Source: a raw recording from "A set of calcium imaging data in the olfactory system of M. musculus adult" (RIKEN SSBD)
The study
In vivo two-photon GCaMP imaging of sensory neurons, their axon terminals in glomeruli, and mitral/tufted cells, comparing activity during different nasal airflows and odor dilutions.

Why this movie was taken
It is one of many recordings, made to compare airflow patterns with and without odor; a periodic-airflow recording with the same odor label is also in the set. Here mitral/tufted cells (dendrites in glomeruli, inferred) are filmed in a living mouse. Odor (amyl acetate 1:10000) and continuous airflow are inferred from file labels; the odor itself may be pulsed. GCaMP variant is not recorded. Both panels show the same 509 x 24 µm strip. Top, gray: fluorescence, lightly smoothed. Bottom: dF/F against the mean of 41-46 s, blurred by 4 µm: black no change, red/yellow/white increases (+30/+80/+150% or more), blue/cyan decreases (-25/-50%). 188 frames, 0.106 s apart, each the mean of 3 scans, cover 41.0 to 60.8 s of a 315 s recording. Stimulus times are not recorded; the first of six presentations is inferred at about 48 s from other sampled trials. Motion and bleaching are uncorrected, and detector offset is not subtracted.

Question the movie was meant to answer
Does fluorescence in this strip change around the inferred odor time under continuous airflow, and if so where and when?

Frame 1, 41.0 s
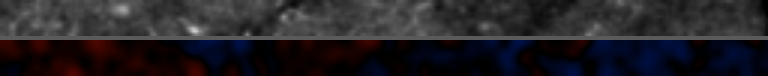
Mitral and tufted cells, the output neurons of the olfactory bulb, probably fill this strip with the dendritic tufts they send into glomeruli. Each glomerulus collects axons from sensory neurons that express one odorant receptor. Those axons release glutamate onto the tufts, while periglomerular and granule cell inhibition trims the response. Depolarization and spikes let calcium into the dendrites, and GCaMP brightens as it binds that calcium, so the signal follows firing indirectly and with a lag. In other work, sensory neurons also respond to the mechanical force of airflow, and rhythmic flow can pace mitral/tufted cells. Continuous flow should remove much of that pacing, so this recording asks what amyl acetate evokes without it.

The network now appears to be at baseline, about 7 s before the inferred odor. A mottled neuropil with a few small bright spots, perhaps dendrites or cell bodies, shows resting fluorescence. Calcium signal is slightly above the reference mean over much of the half with the brightest spots and slightly below it over much of the other half. These weak, broad deviations could be ongoing activity, but noise or slight tissue motion could also produce them, and no single glomerulus stands out as active.

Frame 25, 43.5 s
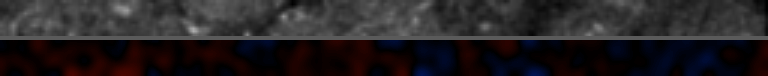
Mitral and tufted cells probably fire on their own here, about 5 s before the inferred odor, so the baseline is not silent. Near the middle of the strip, a patch with a core roughly 65 µm wide, about the size of a glomerulus, rises about 10% above the reference near 42.3 s. A thin process inside it, probably a dendrite, brightens too. Most of the excess is gone in the next 0.1 s; a weak remnant of about 4% lingers to 42.9 s and is lost by 43.1 s. A smaller patch around a bright spot in the dimmer half had risen by about 6% near 41.8 s, so the two did not peak together.

A burst shared by the tufts of one glomerulus, through common sensory input or dendritic coupling, could give such a compact, brief rise. The tissue does not visibly slide sideways, and separate patches move at separate times, so motion of the whole brain is a weaker explanation, although the fall is quick for GCaMP. The reference includes these transients, so quiet tissue can read slightly negative. The earlier imbalance between halves has largely faded, so it was a passing fluctuation.

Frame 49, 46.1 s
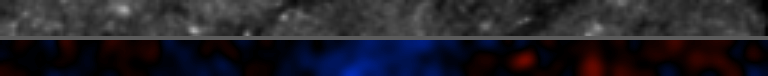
Mitral and tufted cells keep up weak, local activity before the inferred odor, without settling into a sustained response. The central patch that rose at 42.3 s rises again by about 12% at 43.7 s, dips about 8% below reference near 44.8 s, returns, and dips again at 46.1 s. The other territories keep their own time: the neuropil around the brightest spots dips at 45.2 s and rises about 7% at 45.8 s, and a patch in the dimmer half rises about 10% at 44.3 s and again at 45.4-45.6 s. Each swing fills a compact block of tissue about the size of a glomerulus and stops at its edge.

Tufts sharing one glomerulus also share sensory input and are coupled to one another, so bursts and pauses common to those tufts would produce such blocks. The dips could then be pauses in ongoing firing, through lost drive or local inhibition, which the movie cannot separate. Movement of the whole brain should change neighboring glomeruli together, which is not the pattern here, though a thin process newly appearing in the dark gap at 46.1 s could be either slight refocusing or dendritic calcium. These swings set the noise level an odor response must exceed.

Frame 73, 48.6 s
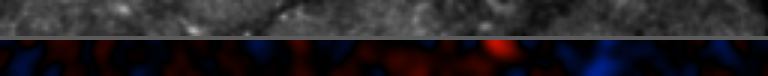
Mitral and tufted cells show no clear odor response yet, about 0.6 s after the inferred onset. The neuropil around the brightest spots instead swings between about 9% above and 5% below reference: low at 46.5 s, high at 46.9 s, low at 47.5 s, high at 47.8 s, low at 48.2 s and back to reference by 48.6 s. The central patch dips weakly at 46.9 and 47.8 s, when that neuropil is high, but elsewhere the two show no fixed relation. The patch in the dimmer half swings by about 7% at times of its own.

Independent, weak bursts in separate glomeruli fit this best. The brightest spot flashes in step with the neuropil around it, as a dendrite belonging to the same glomerulus should. The swings show no steady beat, as expected if continuous flow gives the sensory neurons no repeated push; in rats, continuous clean airflow likewise evoked no slow bulb rhythm (PMC3027679).

The most persistent rise is local: a curved process in the dimmer half, probably a dendrite, is raised by roughly 10-15% from 47.6 to 48.6 s. It could carry dendritic calcium, but it rose before the inferred odor and lies at the strip's edge, where slight drift could bring it into view.

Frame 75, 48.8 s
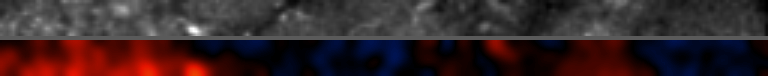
Mitral and tufted cells in the half with the brightest spots are probably starting to respond to odor, about 0.7 s after the inferred onset. Their neuropil is near reference at 48.6 s, begins to rise around the brightest spots at 48.7 s, and by 48.8 s averages about 15% above reference, with local peaks near 40%, across about 130 µm. This is nearly twice any earlier swing there. The block that rises is the same one that swung as a unit before the odor, so it is probably one large glomerulus rather than two neighbors. The brightest spot and several small ones intensify without moving. That fits calcium entering many dendrites at once as sensory axons release glutamate, and persistence will be the test.

The rise stops before the dark gap, and the central neuropil stays slightly below reference, so any drive is selective. Lateral inhibition could lower the center, but the dip is within earlier swings. A patch in the dimmer half, below reference at 48.6 s, turns about 7% positive; this too is within its earlier swings, so a second response there is not yet established. The curved process stays raised as before, so it does not mark this onset.

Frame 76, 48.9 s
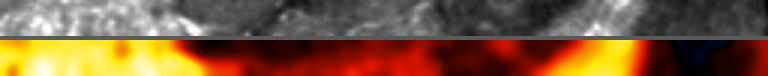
Mitral and tufted cells are now responding strongly in two separate territories, almost certainly to odor, about 0.9 s after the inferred onset. In one 0.1 s step, the neuropil around the brightest spots climbs from roughly 15% to about 100% above reference, still across about 130 µm. A patch 50-60 µm wide in the dimmer half jumps from about 7% to about 70%, with parts above 90%. Many tufts filling with calcium together suggests synchronous glutamate release from sensory axons, probably amplified by coupling among tufts sharing a glomerulus. Tissue motion is a very unlikely explanation, because both territories far exceed the earlier swings.

Their sharp borders look glomerular and enclose the same blocks of neuropil that swung as units before the odor: mouse glomeruli have a median effective diameter of about 78 µm (PMC12686850). Each probably receives axons whose receptor binds amyl acetate, while tissue beyond the second patch stays near reference. The center rises only about 20%, through weaker or later drive or light from out-of-focus active dendrites. Since it rises rather than falls, its dip at 48.8 s gives no support for lateral inhibition.

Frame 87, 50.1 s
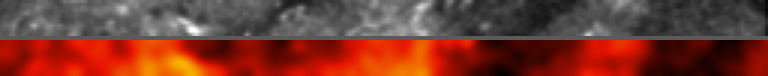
The mitral/tufted response now spreads to a third territory and becomes rhythmic. The central neuropil, about 100 µm across, rises from roughly 20% to about 100% by 49.2-49.3 s, after the two early territories peak near 130% and 110% at 49.1 s. All three then wax and wane: the early pair falls to about 75% and 55% by 49.4-49.5 s and peaks again near 49.7 s, while the center bottoms near 45% at 49.6 s and peaks again at about 49.8 s. By 50.1 s all have dropped to about 25-40%.

Two peaks 0.55-0.6 s apart suggest bursts of firing paced by pulsed odor, breathing or circuit inhibition. The baseline had no such beat, so the rhythm came with the odor rather than from steadily repeated airflow pulses. The center's lag of 0.1-0.2 s could reflect weaker or slower receptor drive; in the mouse bulb, onset latencies of glomerular interneurons differ between glomeruli by up to about 150 ms (PMC6397951). Fine processes keep their positions and the territories lag each other, so a shared focus shift is unlikely.

The center's strong, delayed rise shows it has its own response, so out-of-focus light cannot explain most of its signal. Continuous flow evidently does not abolish rhythm here.

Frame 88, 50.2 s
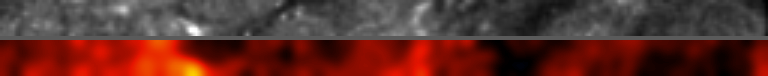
Mitral and tufted activity is now probably subsiding in the center and the dimmer half, while the tufts around the brightest spots lose their calcium more slowly. In one 0.1 s step, the second territory falls from about 25% to 13% above reference and the center from about 40% to 20%, leaving a narrow process in the center higher at about 27%. The brightest-spot territory slips only from about 33% to 25%; its part next to the dark gap holds 35-40%, and the brightest spot stays near 70%.

Weaker glutamate input, or inhibition by periglomerular and granule cells, could end firing sooner in some glomeruli than others. Halving in a single step is fast for GCaMP to release calcium, so firing has probably all but stopped in the two falling territories, and slight tissue motion could have sharpened the step.

The two early territories peaked together twice but now diverge. A third shared peak would be due about now and is not evident, so the 0.6 s rhythm remains tentative.

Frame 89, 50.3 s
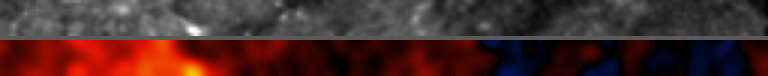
Mitral and tufted activity is now largely confined to the territory around the brightest spots, so the glomeruli keep diverging. That neuropil still averages about 25% above reference and reaches 35-40% in the part next to the dark gap, with its brightest spot near 65-70%. In the same 0.1 s, the center falls from about 20% to 7%, and its narrow process loses most of its excess. The second territory returns to about reference.

Longer-lasting receptor drive, or weaker local inhibition, could keep one glomerulus's tufts depolarized while calcium clears from the others. Because the part near the gap holds best, its tufts may differ from the rest in drive or in how they clear calcium. The slight negatives lie within pre-odor swings, so they are not evidence of inhibition. Tissue beyond the second territory, which responded little, drops from about 5% to just below reference, also a change within its earlier swings. The steady brightest-spot territory argues against a uniform loss of light. Whether this ends the response in the center and dimmer half, or is a trough between bursts, is still open.

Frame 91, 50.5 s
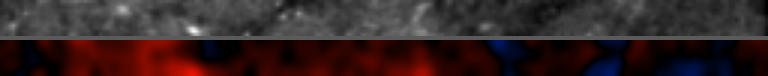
Mitral and tufted cells around the brightest spots are now losing calcium from their tufts too, so the last strongly active territory is subsiding. Its neuropil slips to about 19% above reference by 50.4 s and to about 9% by 50.5 s; the side next to the dark gap keeps about 15%, while the end farthest from the center returns nearly to reference. The brightest spot falls from nearly 70% to roughly 30% but stays in place. Firing there has probably slowed or stopped as glutamate input wanes or local inhibition builds. This territory outlasted the others by only a few tenths of a second, so its drive need not be much longer-lasting.

The center dips to about 3%, then recovers to about 8%, slightly more along its narrow process. That could start another burst, but the change is no larger than the swings before odor. The second territory stays at about reference, with no sign of renewed firing.

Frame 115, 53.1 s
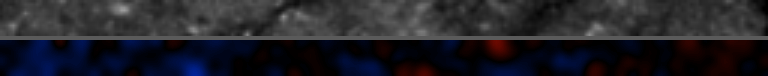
Mitral and tufted cells fire what are probably weak after-bursts, and the odor response then gives way to baseline-like fluctuation. At 51.0 s the brightest-spot territory and the center rise together to about 15% above reference, more than either reached before odor, so the center's earlier fall was a trough. The brightest-spot territory pulses again alone, to about 12% at 51.5 s and 7% at 52.2 s, while the center is near reference by 51.3 s. The second territory does not join at 51.0 s; its 7% rise at 51.2-51.3 s lies within its earlier swings, so its strong response ended by about 50.3 s. The main response lasted under 2 s, with after-bursts to about 51.5 s. Waning glutamate release, with local inhibition, could end it.

The after-bursts in the brightest-spot glomerulus are 0.5-0.7 s apart, similar to the first two peaks, so the same pacing may continue weakly. Its brightest spot brightens and dims with the surrounding neuropil, as a dendrite of the same glomerulus should, and this does not require movement through focus. The center rises on its own schedule, by about 10% at 52.6 s. By 53.1 s both are within their pre-odor range, and the slight negatives do not establish inhibition.

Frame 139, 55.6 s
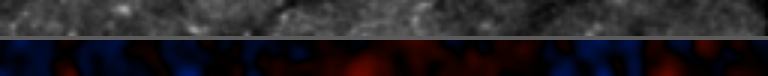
Mitral and tufted cells show no renewed odor response, and the strip stays in baseline-like fluctuation about 5-7.5 s after the inferred onset. The central neuropil rises about 10% at 54.0-54.1 s, drops to 8% below reference by 54.8 s, and is only weakly positive at 55.6 s. The brightest-spot territory dips 8% at 54.4 s and is back near reference at 54.6-54.8 s. The two territories are sometimes opposite and sometimes not, so separate weak bursts and pauses in each glomerulus explain them better than one tilting movement. In the dimmer half, a small bright structure, perhaps a dendrite, fades almost completely at 53.5 and 54.3 s and returns each time; the neuropil of its whole glomerulus dims with it, so its calcium may simply follow that glomerulus.

The brightest-spot and second territories now average about 3% below reference, while a bright spot that varies little, other bright structures and the poorly responding tissue beside them hold within about 2%. Uniform bleaching therefore does not explain the drop. Lingering inhibition, sensory adaptation or reduced spontaneous firing could, but so could a small local focus drift, so post-odor suppression remains unproven.

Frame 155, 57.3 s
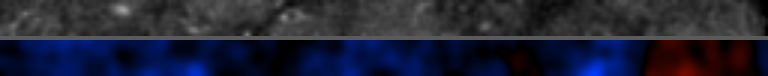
Mitral and tufted cells show no renewed odor response about 7.5-9.3 s after the inferred onset. The brightest-spot and second territories hover about 3-9% below reference much of the time; the former returns to reference only briefly at 56.8 s, when the center is about 3% above it. Two small bright structures in opposite halves, perhaps dendrites or cell bodies, fade together at 56.1 s, return partly by 56.6 s and fade again at 57.3 s. Each dims with the neuropil of its own glomerulus, so the fading could be lowered calcium as well as slight refocusing.

At 57.3 s the three territories that answered the odor are low together, by about 7-9%. A shared loss of drive or a slight common movement could both do this, and one such coincidence cannot decide between them.

At the same moment, neuropil about 70 µm wide at the far end of the dimmer half, which hardly answered the odor, rises about 5%. It probably belongs to another glomerulus, and local spontaneous firing could lift it, but a single weak rise is not yet evidence of that.

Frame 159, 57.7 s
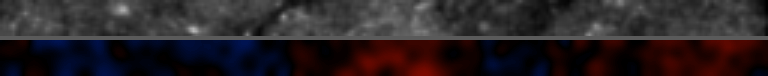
Mitral and tufted tufts in the central neuropil may be firing a weak spontaneous burst, but the strip as a whole still looks like baseline fluctuation, nearly 10 s after the inferred odor onset. The center climbs from about 7% below reference at 57.3 s to about 11% above it by 57.6 s across about 80 µm, then eases slightly. Its gradual rise over about 0.3 s, as fine processes brighten, could reflect calcium entering the dendrites of one glomerulus. It stays far below the odor response and matches the central rises seen before odor, while the brightest-spot territory remains slightly below reference.

A focus shift is possible, because the small structure in the dimmer half that faded at 57.3 s returns during the center's rise. The brightest spot in the other half lags, however, and its neuropil stays low, so one movement of the whole strip would not account for all of this. The far-end rise largely disappears by 57.5 s and returns to about 6% by 57.7 s, so it could be a second weak event with its own timing.

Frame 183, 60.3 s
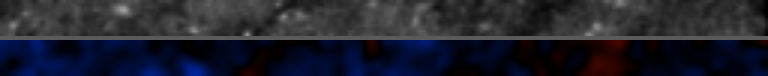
Mitral and tufted cells show no renewed odor response through about 12 s after the inferred onset, so the only strong activity in the movie remains the burst from 48.8 to about 50.5 s with its weak after-bursts. The possible spontaneous burst in the center is near reference by 58.0 s and does not clearly recur.

Neuropil at the far end of the dimmer half stays about 5-9% above reference from 57.8 to 58.3 s and remains weakly raised until about 59.2 s. This block hardly answered the odor and swings as a unit with sharp edges, so it is probably another glomerulus with weak, sustained activity of its own, though drift could also do it.

Two small structures in opposite halves, which faded together earlier, now partly alternate: near 59.5 s the one in the brighter half is at or slightly above reference while the other is low, and the reverse holds at 60.2-60.3 s. Each follows its own glomerulus, so independent calcium changes fit at least as well as tilting tissue. The brightest-spot territory is mostly 3-8% low but rises about 6% above reference at 58.7-58.8 s and 3% at 59.5 s, so unbroken post-odor inhibition is unlikely.

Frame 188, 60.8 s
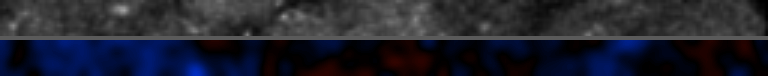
Mitral and tufted cells end the movie in baseline-like fluctuation, with no second odor response. A small structure in the dimmer half, perhaps a dendrite or cell body, fades almost completely between 60.3 and 60.4 s, and the neuropil around it drops from about 3% above to 2% below reference, reaching 6% below by 60.5 s. The small change stays within that glomerulus's usual swings, so either a pause in firing or slight tissue movement could cause it.

Neuropil at the far end of the dimmer half reaches about 5% above reference at 60.6 s, then weakens. With its longer rise at 57.7-59.2 s, weak recurring firing there is possible. The center is weakly positive only in the last frame, too brief to call a burst. The brightest-spot territory stays 6-9% low. Neighboring tissue held steady through the post-odor seconds, so uniform bleaching is not the cause; local drift, reduced spontaneous firing or mild suppression remain unresolved.

Overall, three territories probably responded to odor from about 48.8 to 50.5 s, two with weak after-bursts at 51.0 s. Their peaks were staggered and rhythmic despite continuous airflow; one presentation cannot establish what paced them.

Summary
Mitral and tufted cells receive glutamate from odorant receptor-specific sensory axons in glomeruli, while local interneurons limit their firing. GCaMP reports the resulting calcium indirectly and with a lag. From 41 to 48.6 s the strip showed only weak swings, up to about 12%. Each filled one glomerulus-sized block, the blocks swung independently, and the tissue did not slide sideways, so most swings are probably spontaneous activity of separate glomeruli rather than motion. The same blocks then bounded the odor response. From about 48.8 s, neuropil around the brightest spots began to rise, and by 49.1 s it and a second, separate territory averaged about 130% and 105-110% above reference. A central territory followed, reaching about 100% by 49.2-49.3 s. Activity peaked again near 49.7-49.8 s and subsided unevenly by 50.5 s. At 51.0 s the brightest-spot and central territories shared a rise of about 15%, and the former pulsed again at 51.5 s. A fourth block at the far end hardly responded. Selective receptor drive, shaped by local inhibition, could explain this pattern. Afterward, only baseline-like fluctuation followed through 60.8 s.

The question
Yes for where and when; partly for cause. Three glomerulus-sized territories rise well beyond earlier swings, starting at 48.8 s in the brightest-spot half, by 48.9 s in the dimmer half and by 49.0 s in the center, which reaches half its peak about 0.1 s after the others. The main response ends by about 50.5 s and weak after-bursts by about 51.5 s. The frames at 48.8, 48.9, 49.2, 50.3 and 51.0 s show this best, against the pre-odor frames. The true odor time is not recorded, so the link to amyl acetate is probable, and latency is uncertain. In the matching periodic-flow recording, the territories swing together about every 0.6 s before odor; under continuous flow they do not. Continuous flow thus removes the shared baseline beat, as in rats given continuous clean air (PMC3027679), yet the odor response still comes in two strong peaks in both. This rests on one presentation of each. Uncorrected motion in depth and detector offset make amplitudes approximate. The brightest-spot and second territories read about 3% low afterward while neighboring tissue does not, which argues against uniform bleaching but does not prove suppression.

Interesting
1. The central territory rises about 0.1 s after the other two and lags their second peak by 0.1-0.2 s. Lower receptor affinity or early inhibition could delay its tufts. I am fairly sure of the lag in this trial, unsure of the cause. Test by repeating trials across concentrations, imaging sensory terminals alongside, and blocking GABA receptors.

2. The early peaks recur 0.55-0.6 s apart despite continuous flow and a baseline without that beat. Pulsed odor, breathing or circuit feedback could pace them. I am confident of two peaks, but confidence in a sustained rhythm is low. Test by recording respiration and odor concentration, with a calcium-insensitive reference fluorophore.

3. Before and after odor, each glomerulus-sized block fluctuates as a unit and nearly independently of its neighbors, within the borders the odor later reveals. Shared spontaneous sensory input or coupling among tufts could cause this. I am fairly sure of the pattern, moderately sure it is calcium. Test with a reference fluorophore, by closing the airflow, and by silencing sensory axons.

